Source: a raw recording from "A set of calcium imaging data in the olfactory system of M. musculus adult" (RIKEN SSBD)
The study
In vivo two-photon GCaMP imaging of the adult mouse olfactory system (sensory neuron cell bodies, their axon terminals in glomeruli, mitral/tufted cells), comparing activity during nasal airflow and during odors at several dilutions.

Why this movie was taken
It is one of many odor trials, scanned as a narrow strip at about 28 Hz to follow single sniff cycles. The mouse is tracheotomized, with artificial sniffing (one cycle per 0.6 s, inferred). GCaMP3 (brighter when calcium rises) reports mitral/tufted cells, inferred to be dendrites in glomeruli. Odor: benzaldehyde 1:100 (inferred from label), for 12 s. Stimulus times are not recorded; onset near 55 s is inferred from sampled trials of the series. Both panels show the same 417 x 24 µm strip. Top: fluorescence, lightly smoothed. Bottom: dF/F against the 48-53 s mean, blurred 4 µm: black no change; red +30%, yellow +80%, white +150% or more; blue -25%, cyan -50%. There are 267 frames, 0.105 s apart, each averaging 3 scans, covering 48.0-75.9 s of an 81 s recording. No motion or bleaching correction; detector offset not subtracted.

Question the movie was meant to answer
Does the calcium signal along the strip change around the odor period and, if so, where, when, in which direction, and with any relation to the sniff cycle?

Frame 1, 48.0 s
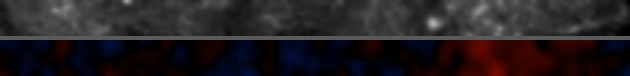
The strip crosses the glomerular layer of the olfactory bulb, where sensory axons carrying one receptor type converge on each glomerulus and release glutamate onto the dendritic tufts of mitral and tufted cells. Those cells send the odor signal on to the cortex, while periglomerular and other local interneurons restrain them. Calcium enters the tufts through glutamate receptors and voltage-gated channels, so GCaMP3 reports excitation there, though it smooths and lags the spikes. Because a pump draws air through the nose every 0.6 s, any rhythm reflects the imposed airflow; in other work, sensory neurons respond to air pressure as well as to odorants [PMC8007577]. The trial asks which tufts benzaldehyde excites or suppresses, and whether it changes that rhythm.

The odor has probably not arrived yet, but the tufts are not uniformly quiet. Mottled neuropil with a few bright profiles fills the strip, and one broad territory beside the brightest compact profile averages about 6% above its own 48–53 s mean, reaching about 15% at its most active spots, while the rest scatters around zero. That territory is probably one glomerulus, or neighbouring ones, caught near a peak of airflow-driven or spontaneous activity. A single frame cannot separate these from slow drift or tissue movement; repetition every 0.6 s would favour airflow.

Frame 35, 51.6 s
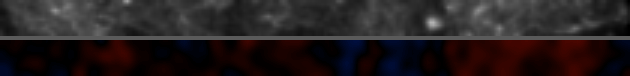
Before the expected odor, the tufts already follow the imposed airflow weakly. In the territory beside the bright compact profile, in the adjoining one across that profile and in the one at the far end of the strip, calcium rises and falls about every 0.6 s, mostly within 10% of baseline. Crests near 48.4, 49.0, 50.2 and 51.5 s recur in nearly the same phase across distant territories, as expected if each pump stroke drives many sets of sensory axons, probably through pressure. The stretch next to the far-end territory barely cycles, within about 2–3%, so the rhythm belongs to particular glomeruli and is not a brightness pulse of the whole tissue.

Stroke-to-stroke variation differs between neighbours. The adjoining territory has two unusually large crests, about 12% at 49.7 s and 16% at 50.2 s, then dips to about -10% at 51.1 s, while the territory beside the profile stays within 6–7% of its mean. Spontaneous input or local inhibition probably adds this variation. Later changes must exceed or outlast fluctuations of roughly 10–15% to count as odor responses.

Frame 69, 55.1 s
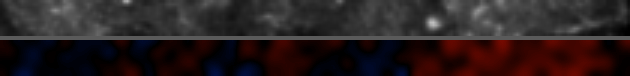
Neighbouring tufts keep following the airflow with separate slow trends, and no clear benzaldehyde response has emerged by 55.1 s. The territory beside the bright compact profile crests about every 0.6 s and returns to or just below baseline between crests until about 53 s. From 54.2 s its level climbs, reaching about 10% at 55.0 s. Because that rise began before the expected onset and stays within the earlier fluctuations, it may be ongoing airflow-driven or spontaneous input; the first odor could be adding to it only at the very end.

Across the profile, the adjoining territory drifts low from 53.3 s, to about 9% below its mean at 54.6 s, then crests about 5% above it at 54.9 s and is near baseline at 55.1 s. Interneuron inhibition from the active neighbour could cause the low spell, but so could a lull in its own sensory input. Its small crests still arrive in step with the far-end territory, so sniff-locked drive reaches all three before any odor.

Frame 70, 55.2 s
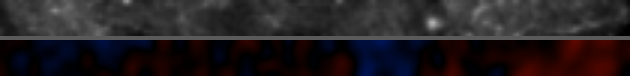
The tufts beside the bright compact profile pass from a crest toward a trough of the weak airflow rhythm, about 0.2 s after their 55.0 s crest. Those nearest the profile lose most of their small excess within a 0.1 s step, from about 9% to 1% above baseline, while those farther out ease only from about 9% to 7%. Both halves have crested almost together until now, so one uneven step is more likely noise or slightly different input than proof of two glomeruli.

Across the profile, the adjoining territory slips from about 1% to 4% below its mean, well inside its earlier range. The next trough of the same rhythm, reduced sensory input or interneuron inhibition would all look alike here. A change of a few percent could also include slight focal movement, but bright profiles stay in place. With no broad or lasting rise, benzaldehyde has still not produced a recognizable response.

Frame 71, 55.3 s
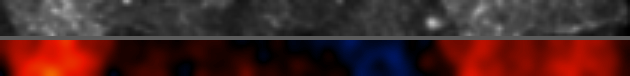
Tufts in two separate glomerular territories load calcium together within 0.1 s, the first change here that could be an odor response. At the end of the strip far from the bright compact profile, a patch about 55–60 µm wide, the size of a glomerulus, jumps from slightly below baseline to roughly 30–35% above it. The territory beside that profile rises across its full width to about 20%, so it lags the distant one slightly in this step.

Such synchrony between distant territories fits one inhalation driving two sets of sensory axons, with glutamate depolarizing their tufts. The jump is already two to three times larger than the airflow rhythm before it. The timing suits benzaldehyde, but an unusually strong airflow response could do this; persistence or growth over later cycles would favour odor. Tissue between them changes little and bright profiles hold their positions, arguing against lateral movement of the whole strip.

Across the profile, the small dip persists at about 5%. It began before this surge, so the surge did not start it, though inhibition may help maintain it.

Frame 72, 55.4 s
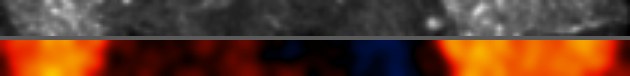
The tufts in both responding territories keep loading calcium, now several times beyond the earlier fluctuations of about 10%, so a benzaldehyde response becomes the leading explanation. Both reach roughly 50–60% above baseline. The territory beside the bright compact profile climbs faster in this step and catches up with the distant one, including the near half that was at baseline at 55.2 s. Tufts across each territory brighten in place, as expected if many sensory terminals of one receptor type release glutamate together. GCaMP3's slow rise means the spiking burst probably started earlier and may already have peaked.

The response stops sharply at the territory borders, and the tissue between shows only weak, patchy change, which argues for glomerulus-specific drive over general brightening. The dipped territory does not sink further as its neighbour surges, staying about 4% low, so fast lateral inhibition gains no support from this step; delayed inhibition remains possible. An unusually strong airflow response is not excluded until later cycles show whether the rise persists.

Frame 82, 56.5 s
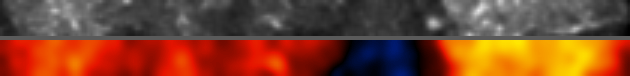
Benzaldehyde is now the best explanation, because tufts in both responding territories stay excited through another imposed sniff and repeat the response. The territory beside the bright compact profile crests near 75% above baseline at 55.6–55.7 s, falls to 55% at 55.9 s, crests at 105% at 56.2 s and falls to about 65% by 56.5 s. The distant territory cycles in step, slightly ahead, at about 55%, 31%, 65% and 40%, so it too grows on the second sniff and clears proportionally more between sniffs. Crests 0.6 s apart mean each inhalation delivers a fresh burst of sensory glutamate, while GCaMP3's slow decay and perhaps sustained firing hold up the troughs.

Dendrites in the tissue between, nearly silent at 55.4 s, join later: one short profile reaches roughly 60% by 56.3 s, and a separate fine one, nearer the distant territory, is past 35% by 56.5 s. Scattered light may add to the broad rise, but not readily to these focal ones.

The dipped territory stays 4–7% low through two sniffs, without the crests it showed before. Loss of its airflow response, by inhibition or by lost input, fits better than a mere offset in level.

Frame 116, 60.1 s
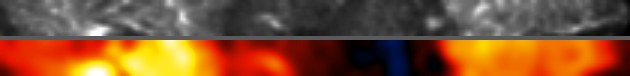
Benzaldehyde recruits a third set of tufts, slowly, while each sniff keeps re-exciting the two early territories. Dendrites next to the distant territory climb from about 27% to 50% between 56.5 and 57.1 s, then build to about 75–90% by 60.1 s across roughly 80–90 µm; one compact profile reaches about 140%, and a fine profile among them about 100%. This is probably a late-responding glomerulus. Weak sensory input summing over sniffs, recurrent excitation or fading inhibition could delay it, with GCaMP3 accumulation adding to the climb.

The early territories cycle every 0.6 s with sniff-sized swings, between about 50 and 100% beside the bright compact profile and between about 40 and 78% in the distant one, and their crests shrink only slowly. Once established, the late tufts cycle in the opposite phase: they dim as the early ones brighten and crest in their troughs. Each inhalation may therefore first recruit interneurons that briefly suppress the late tufts; a sensory input delayed by half a cycle would look similar. Scattered light from the neighbours would have the wrong sign.

The dipped territory eases to about 2% low near 57.5 s and returns to about 4%, with almost no sniff cycle left.

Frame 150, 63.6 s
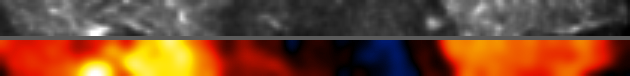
Benzaldehyde holds the tufts in a sustained, sniff-paced pattern, with weak responses fading around strong ones. The late-responding glomerulus stops building: its tufts cycle between about 60 and 90% and its compact profile stays near 110–140%, so calcium entry and clearance are roughly balanced. It still crests in the troughs of the early territories, which argues for a stable half-cycle offset, whether from phasic inhibition or delayed input.

The early territories answer every inhalation but weaken gradually. Crests beside the bright compact profile fall from about 84 to 71% above baseline, and the distant territory swings between about 60 and 30%, with its crests falling to the mid 50s. Adaptation of sensory axons or growing inhibition could explain this.

A short dendritic profile between the late glomerulus and the dipped territory loses more than half its excess calcium, falling unevenly from about 45% to below 20%, probably for similar reasons.

The dipped territory sinks again, from about 4% to 6–7% low over some 30 µm, and shows no sniff crests. Sustained inhibition or lost airflow drive fits; bleaching alone would not remove the rhythm, which the neighbouring tufts retain.

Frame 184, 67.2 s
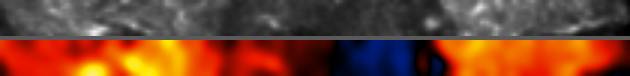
Odor drive eases slightly while every sniff still reaches the tufts. The late-responding glomerulus keeps cycling opposite to the early ones; its crests fall from about 88 to 74% and its troughs from about 65 to 57%, and its compact profile drifts from about 130% toward 110%. The decline begins before the expected odor end near 67 s, favouring sensory adaptation or slowly strengthening inhibition over odor removal; bleaching may add a little. At 67.2 s its tufts are on the low side of their cycle, so that level exaggerates the loss.

The territory beside the bright compact profile still swings between about 35 and 70%, and the distant one between about 25 and 55%, so no odor-offset response has appeared by 67.2 s.

The short dendritic profile beyond the late glomerulus partly recovers, with crests back near 25–33%, which weakens my suggestion of steady adaptation or growing inhibition there.

The dipped territory stays about 6–9% low over roughly 30 µm and remains without a sniff cycle, consistent with sustained inhibition or lost input. The tissue has drifted about 1 µm along the strip, which can create small opposite changes beside the bright compact profile but hardly so broad a dip.

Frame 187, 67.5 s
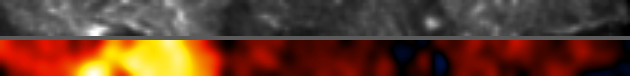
Tufts beside the bright compact profile abruptly lose most of their benzaldehyde response, the first change that looks like odor offset. Across the whole territory, excess calcium drops from about 50% to 12% within 0.3 s, below every trough since onset and at the moment when the next upswing is due. The timing fits odor ending near 67 s, with sensory glutamate release stopping. The fall is only somewhat faster than the falls between earlier sniffs, so halted drive and calcium clearance may suffice; inhibition may help.

The distant territory appears to miss its odor response too: it dips to about 22% and lifts only to about 30%, where previous crests passed 50%. Its weaker upswing may be plain airflow.

The late-responding glomerulus does the reverse, loading calcium from about 60 to 90%, above its last several crests. Part is its usual opposite-phase upswing, but the excess could mean that odor-driven inhibition is lifting, or that odor lingers for sensitive receptors.

The dipped territory jumps from 8% below to about 7% above its mean, its first clear crest since the odor began. Relief from inhibition or return of its airflow input would both do this.

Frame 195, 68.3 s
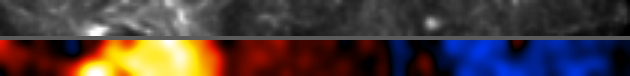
Benzaldehyde drive has ended for both early responders, and the late-responding glomerulus surges. The tufts beside the bright compact profile pass through baseline at 67.7 s and settle about 15% below it, almost territory-wide, with no crest through 68.3 s. More than a full sniff without recovery argues against a deep trough. The undershoot means that these tufts also lose activity included in their pre-odor mean, perhaps through adapted sensory axons, interneuron inhibition or after-hyperpolarization. Bleaching is less likely, since adjoining tissue stays at or above baseline.

The distant territory drops from about 30% to 10% between 67.5 and 67.9 s and does not undershoot.

The late tufts climb from about 90% to 105–114%, higher than at any time during the odor, just as the early ones fall silent. Slow GCaMP3 decay would dim them, so calcium entry must have increased. Release from inhibition driven by the odor-excited glomeruli is a good candidate, with lingering odor or recurrent excitation supplying the drive; their opposite-phase cycling points the same way.

The formerly dipped territory crests at about 11% at 67.6 s and then hovers a few percent above baseline, so it is no longer held down.

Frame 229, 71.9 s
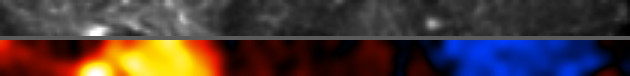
Benzaldehyde's aftermath settles into opposite lasting states. The tufts beside the bright compact profile sink to about 20% below their pre-odor mean by 69.8 s and stay there, with almost no sniff rhythm until about 70.7 s, when small crests reappear in the outer part. More than four seconds of undershoot makes brief after-hyperpolarization unlikely as the sole cause. Loss of both level and rhythm fits adapted sensory axons that no longer answer plain airflow, or prolonged inhibition; in other work, habituation of glomerular responses reflected reduced sensory input [PMC4585128].

The late-responding glomerulus stays strongly excited, easing from about 105% to 80% while its compact profile remains near 130–140%. Such slow loss implies continuing calcium entry, from lingering odor or self-sustaining excitation. Its cycles no longer oppose the airflow: they now crest together with, or just after, those of the distant territory. The opposing timing therefore depended on the odor.

The distant territory stays 10–25% raised and keeps cycling every 0.6 s, so its airflow drive persists.

The formerly dipped territory also regains its rhythm, with crests of about 7–10% at 68.9, 70.0 and 71.1 s. Airflow drive returns there while its neighbour is nearly silent.

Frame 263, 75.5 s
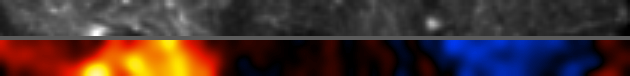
Mitral/tufted dendrites are slowly relaxing from benzaldehyde, but they have not fully returned to their pre-odor state by 75.5 s. The late-responding glomerulus loses calcium unevenly: its tufts fall from about 80% to 55–65%, with a partial rebound to 80% at 73.2 s, and its compact profile to nearer 105–125%. Waning lingering odor or fading self-excitation could explain this.

The silenced tufts beside the bright compact profile begin to answer airflow again. Crests 0.6 s apart grow until those of the outer part approach baseline from 74.4 s, while the near part remains 10–20% low. These crests come about 0.2 s after those of the distant territory, whereas before the odor they were almost together, so the returning drive is weak or delayed. Recovery of rhythm argues further against bleaching and fits reversible sensory adaptation or waning inhibition.

The formerly dipped territory crests at sniff intervals, reaching about 21% on average and 30% at its strongest spots at 73.7 s across about 40 µm, then about 16% at 74.2 s and 10% at 74.9 s. Its airflow response is thus at least as strong as before odor. The distant territory stays 8–22% raised, cycling every 0.6 s.

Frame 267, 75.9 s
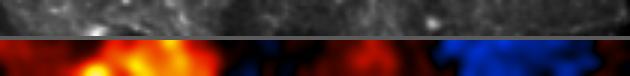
Tufts in the formerly dipped territory take in calcium again, while the neighbouring glomerulus stays mostly suppressed. That territory sits at or just below baseline until 75.7 s, then climbs within 0.2 s to about 15% on average, over 20% at its strongest spots, across about 40 µm. Its dendrites brighten in place, favouring a real burst of input over lateral movement. The rise falls roughly where the 0.6 s series of crests since 73.0 s would place it, after a nearly missed cycle at 75.4 s, so airflow is the likely driver even though cycle strength varies.

Across the bright compact profile, the silenced tufts average about 10% low. Their outer part reaches baseline at 75.6–75.7 s and slips back to about 7% low by 75.9 s, the normal rise and fall of their returning sniff rhythm, whereas the part nearest the profile stays about 15% low. Suppression is therefore local and partial, probably from adapted sensory axons or lasting inhibition, rather than a bulb-wide loss of input.

The late-responding glomerulus remains raised, dimming from about 60 to 53%, so part of benzaldehyde's effect outlasts the movie.

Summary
Sensory axons release glutamate onto mitral/tufted tufts within glomeruli, and local interneurons restrain these tufts. GCaMP3 reports the resulting calcium with a lag. Before the odor, three territories cycled weakly every 0.6 s, mostly within 10% (48.0–55.2 s). At 55.3 s two separated territories loaded calcium together and then answered every imposed sniff for about 12 s. The one beside the bright compact profile crested at 105% at 56.2 s, declining to about 65%; the distant one crested at 78% at 56.7 s, declining to about 55%. A third, probably separate glomerulus built up over seconds to about 60–90% and cycled in the opposite phase. A territory across the bright profile lost its sniff rhythm and stayed about 5% low. At 67.4–67.7 s the first two collapsed, one settling 15–20% below baseline with almost no rhythm until about 71 s. At the same moment the late glomerulus surged to 105–114%, higher than during the odor, and the dipped territory regained its rhythm. The late glomerulus was still about 50–60% up at 75.9 s. Each glomerulus thus had its own timing, probably set by receptor sensitivity, adaptation and inhibition.

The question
Largely answered. Calcium rises in three territories (55.3–55.4 s for the early pair, about 55.6–60.1 s for the late one) and is suppressed in a fourth, where a cycle of about 4% shrinks below 1% from 55.4 to 67.3 s while its neighbours' cycles grow. Three other trials with the same odor repeat all four patterns, though the silencing is less complete early in one. Sniff coupling is clear: a 0.6 s rhythm is present before odor, increases three- to fivefold in the early pair during it, and appears in the late glomerulus half a cycle out of step. At offset, one territory falls below baseline while the late one rises. Limits remain: odor timing is inferred, no airflow record fixes inhalation phase, and no blank-odor trial was examined. Because detector offset was not subtracted, true fractional changes are probably larger.

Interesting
1. The late glomerulus crests in the troughs of the early ones and jumps by about half when they fall silent. Sniff-paced inhibition that lifts at odor offset would explain both, with lingering odor or recurrent excitation holding the signal for more than 8 s; a delayed input could explain the phase but not easily the jump. I am confident of the phase and jump, moderately of inhibition. Block GABA receptors, image the sensory terminals, and measure odor clearance.

2. Tufts beside the bright profile drop below baseline at offset, lose their airflow rhythm for about 3 s, then regain it, cresting later than the distant territory. Adapted sensory axons that answer plain airflow less, or lasting inhibition, would do this. I am confident of the local, reversible loss, not of the cause. Image the axons, and stop the airflow before and after odor to see how much baseline it supplies.

3. The dipped territory loses its airflow rhythm during odor and recovers within a sniff of offset in this trial. Its average level falls only slightly, so the suppression shows mainly as missing crests. Lateral inhibition is plausible, but in other work strong lateral inhibition came from only a few percent of surrounding glomeruli [PMC6367436], and reduced sensory input would look the same. Image its sensory axons, and silence the neighbouring glomerulus.

